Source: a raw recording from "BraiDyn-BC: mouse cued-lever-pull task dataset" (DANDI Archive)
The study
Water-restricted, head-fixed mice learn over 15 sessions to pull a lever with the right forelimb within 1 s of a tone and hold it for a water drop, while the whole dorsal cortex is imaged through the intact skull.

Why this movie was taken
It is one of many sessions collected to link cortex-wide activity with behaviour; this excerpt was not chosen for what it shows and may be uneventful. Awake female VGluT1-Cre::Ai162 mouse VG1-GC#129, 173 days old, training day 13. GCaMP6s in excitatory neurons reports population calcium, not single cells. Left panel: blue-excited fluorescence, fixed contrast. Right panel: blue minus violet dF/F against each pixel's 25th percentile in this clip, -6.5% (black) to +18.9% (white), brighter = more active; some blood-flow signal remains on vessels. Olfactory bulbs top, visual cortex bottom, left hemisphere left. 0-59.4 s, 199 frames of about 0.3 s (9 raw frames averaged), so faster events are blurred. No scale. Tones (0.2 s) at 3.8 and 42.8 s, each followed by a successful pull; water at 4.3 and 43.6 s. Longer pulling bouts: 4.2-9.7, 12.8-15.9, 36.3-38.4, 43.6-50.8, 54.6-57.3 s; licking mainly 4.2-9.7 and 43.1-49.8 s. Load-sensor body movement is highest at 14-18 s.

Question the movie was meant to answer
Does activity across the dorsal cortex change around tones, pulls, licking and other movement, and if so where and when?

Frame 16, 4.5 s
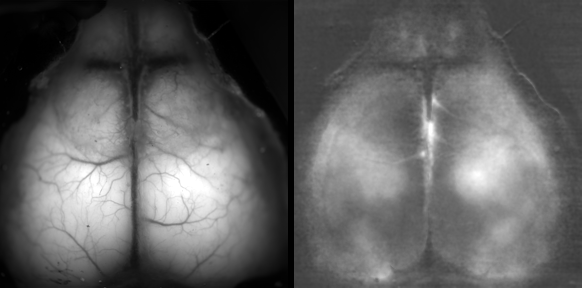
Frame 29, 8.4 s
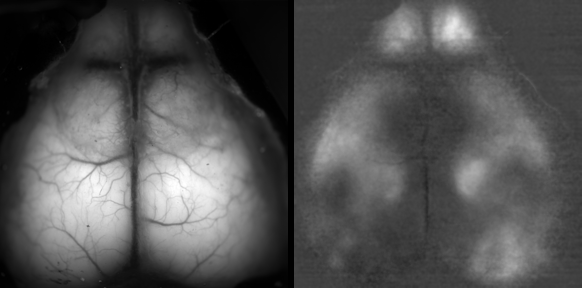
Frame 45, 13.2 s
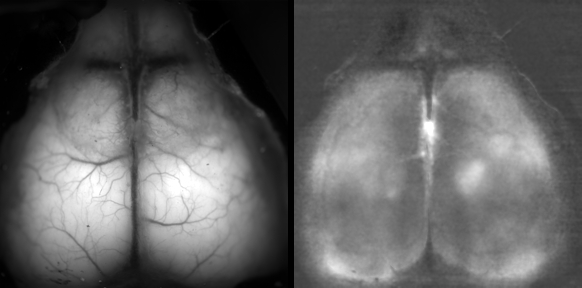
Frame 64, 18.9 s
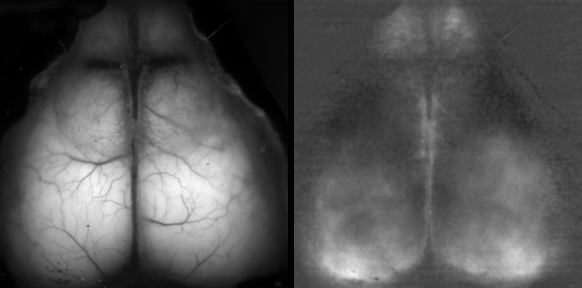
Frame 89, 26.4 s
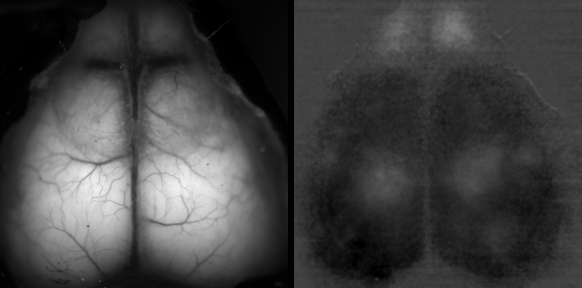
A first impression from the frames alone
Left and right visual cortex repeatedly decouple and trade dominance. Seen: the right visual patch leads at 1.5 and 8.4 s and the left at 11.7 s; the right is raised with a deep left low at 27.0 s; the left is intense with a right low at 32.1 s; the right has a weak patch with a left low at 34.5 s; the left is patchy with a right low at 51.9 s. Limb and frontal patterns are usually far more symmetrical. Known: each hemisphere mainly represents the opposite visual field. Inference: eye movements, unequal visual input or independent internal activity could drive the alternation. A low on one side may partly be delayed blood flow after that side's earlier activity.

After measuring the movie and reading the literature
Left and right visual cortex partly decouple
In awake mice doing a lever task, the left and right primary visual cortices differ in activity by more than the other cortical areas measured, in six of six one-minute movies, but they mostly still rise and fall together rather than taking turns.

First, what could not be tested: no eye trace, darkness or retinotopic map accompanies these movies, so what drives the difference, and whether it is truly monocular cortex, are inferences. The turn-taking claim was tested and failed.

Do the two visual cortices part company? Partly. With the hemispheres folded about the midline, left and right V1 correlate at 0.71 in this movie, against 0.89 for barrel cortex and 0.95-0.97 for limb, frontal and retrosplenial cortex. At 32.1 s left V1 stands at 9.9% and right at -3.1%; at 8.4 s right leads by 6.0%. Six of seven listed episodes have the stated sign; 11.7 s shows none.

They do not trade dominance. The difference changes sign no more than a random signal with the same spectrum in any of six movies. Over all six, both sides moved together in 512 steps and oppositely in 17. This is partial independence on top of shared activity.

V1's left-right difference is the largest of six areas in 6 of 6 movies from four mice. Other measures are less uniform: V1 has the lowest raw correlation of five cortical areas in 5 of 6, but after global-signal removal in only 4 of 6, by 0.01 in the main movie; barrel cortex is the usual competitor. 16131126 is a weak case (0.95), and in 16130838 barrel equals V1 relative to signal size.

Could processing make it? Blue light alone, before violet subtraction, gives V1 the lowest cortical correlation in 6 of 6, twice by only 0.01. The violet difference is smaller, opposite and about 0.9 s late in 6 of 6, like blood flow after one-sided activity; subtraction exaggerates the difference somewhat in five of six. A 20-pixel shift barely helps (0.77). Averaging to 0.3 s cannot create a one-sided signal but hides faster order. The 25th-percentile baseline is set per pixel, so zero and the sign of constant offsets are arbitrary; changes over time are not. Each clip is one minute of 30, so rates should not be generalised.

The difference tracks neither pulling, licking nor body movement: 2 of 36 tests fall below 0.05, about chance. Eye movements or unequal views are the likeliest driver (inference); V1 responds to saccade direction even with retinal activity blocked. Internal events remain possible.

The source paper does not report this in the passages read. Shimaoka and colleagues already showed lower-than-expected bilateral correlation in monocular V1; V1 lies below the same kind of trend here in 6 of 6. Only its appearance in another task and dataset is left. A sound but known feature.

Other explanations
1) Blood-flow residue or violet subtraction as origin: about 5%. Against: blue-only D alone carries it and violet D is smaller and later. Accepted: subtraction enlarges D in five of six movies (main 2.57 to 3.03%; not 16130844) and may deepen late lows.
2) Midline misfit, brain shift or edge effects: about 5%. Against: best match within +/-20 px raises V1 r only to 0.77 in main, authors' motion correction. For: in 16130946 the shift raises it from 0.73 to 0.81, and V1 lies near the lower frame edge.
3) Internally generated one-sided events as main driver: about 25%, not excluded.
4) Push-pull alternation: about 3%. Against: sign changes within or below surrogates in 6 of 6; 17 opposite steps against 512 joint ones over six movies; L-R correlation positive even after global removal.
5) Larger V1 signal simply gives larger D: rejected in 5 of 6 by amplitude-normalised D among cortical areas; not in 16130838.

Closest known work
PMC6510533 (Shimaoka 2019, eLife; opened) is nearest: widefield calcium and voltage imaging in mice; ongoing activity is largely bilateral, but left-right correlation is lower than expected for distance from the midline in monocular V1, passive or active. Same: area, measure, exception to the midline trend. Different: retinotopically defined V1m, visual task, pre-stimulus periods without detected eye movements; here a tone-lever task, anatomical V1, eye movements unknown. Left as new: only that it also appears in this non-visual task and dataset.
PMC9534749 (opened): V1 neurons respond to saccades direction-selectively, even with both eyes blocked by TTX; a candidate driver, but single neurons and no comparison of hemispheres.
PMC10506534 (not opened, abstract): saccade-responsive neurons across mouse visual cortex.
PMC8253780 (not opened, abstract): whisking lowers interhemispheric correlation between barrel cortices; relevant to the low barrel values.

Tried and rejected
Alternation beyond chance: 0 of 6 movies. Task locking of D: 2 of 36 tests below 0.05. Mirror mismatch: V1 stays lower than the limb area after a shift search. Blood flow as origin. Fixed side dominance: median D is -0.65 to +0.69% and both signs occur in every movie.
Went against the reading: the pixel with the lowest mirror r (x > 8, y > 70) lies in or beside V1 in only 3 of 6 movies (elsewhere in 16130844, 16130838 and 16131126), although the pixel with the largest D lies in the visual region in 6 of 6; barrel matches or falls below V1 after global removal in 16131126 and 16130751 and nearly so in main; in 16131126 limb is also lower (0.77 v 0.85); the mid-V1 minimum of r is shallow in 16130844 and 16131126 and sits more medially in 16130946; bulb D relative to amplitude exceeds V1 in 16131126 and 16130946.
V1 boxes were placed after seeing the maps, so their exact values are somewhat favourable. Eight searches found no report of V1 alternation.

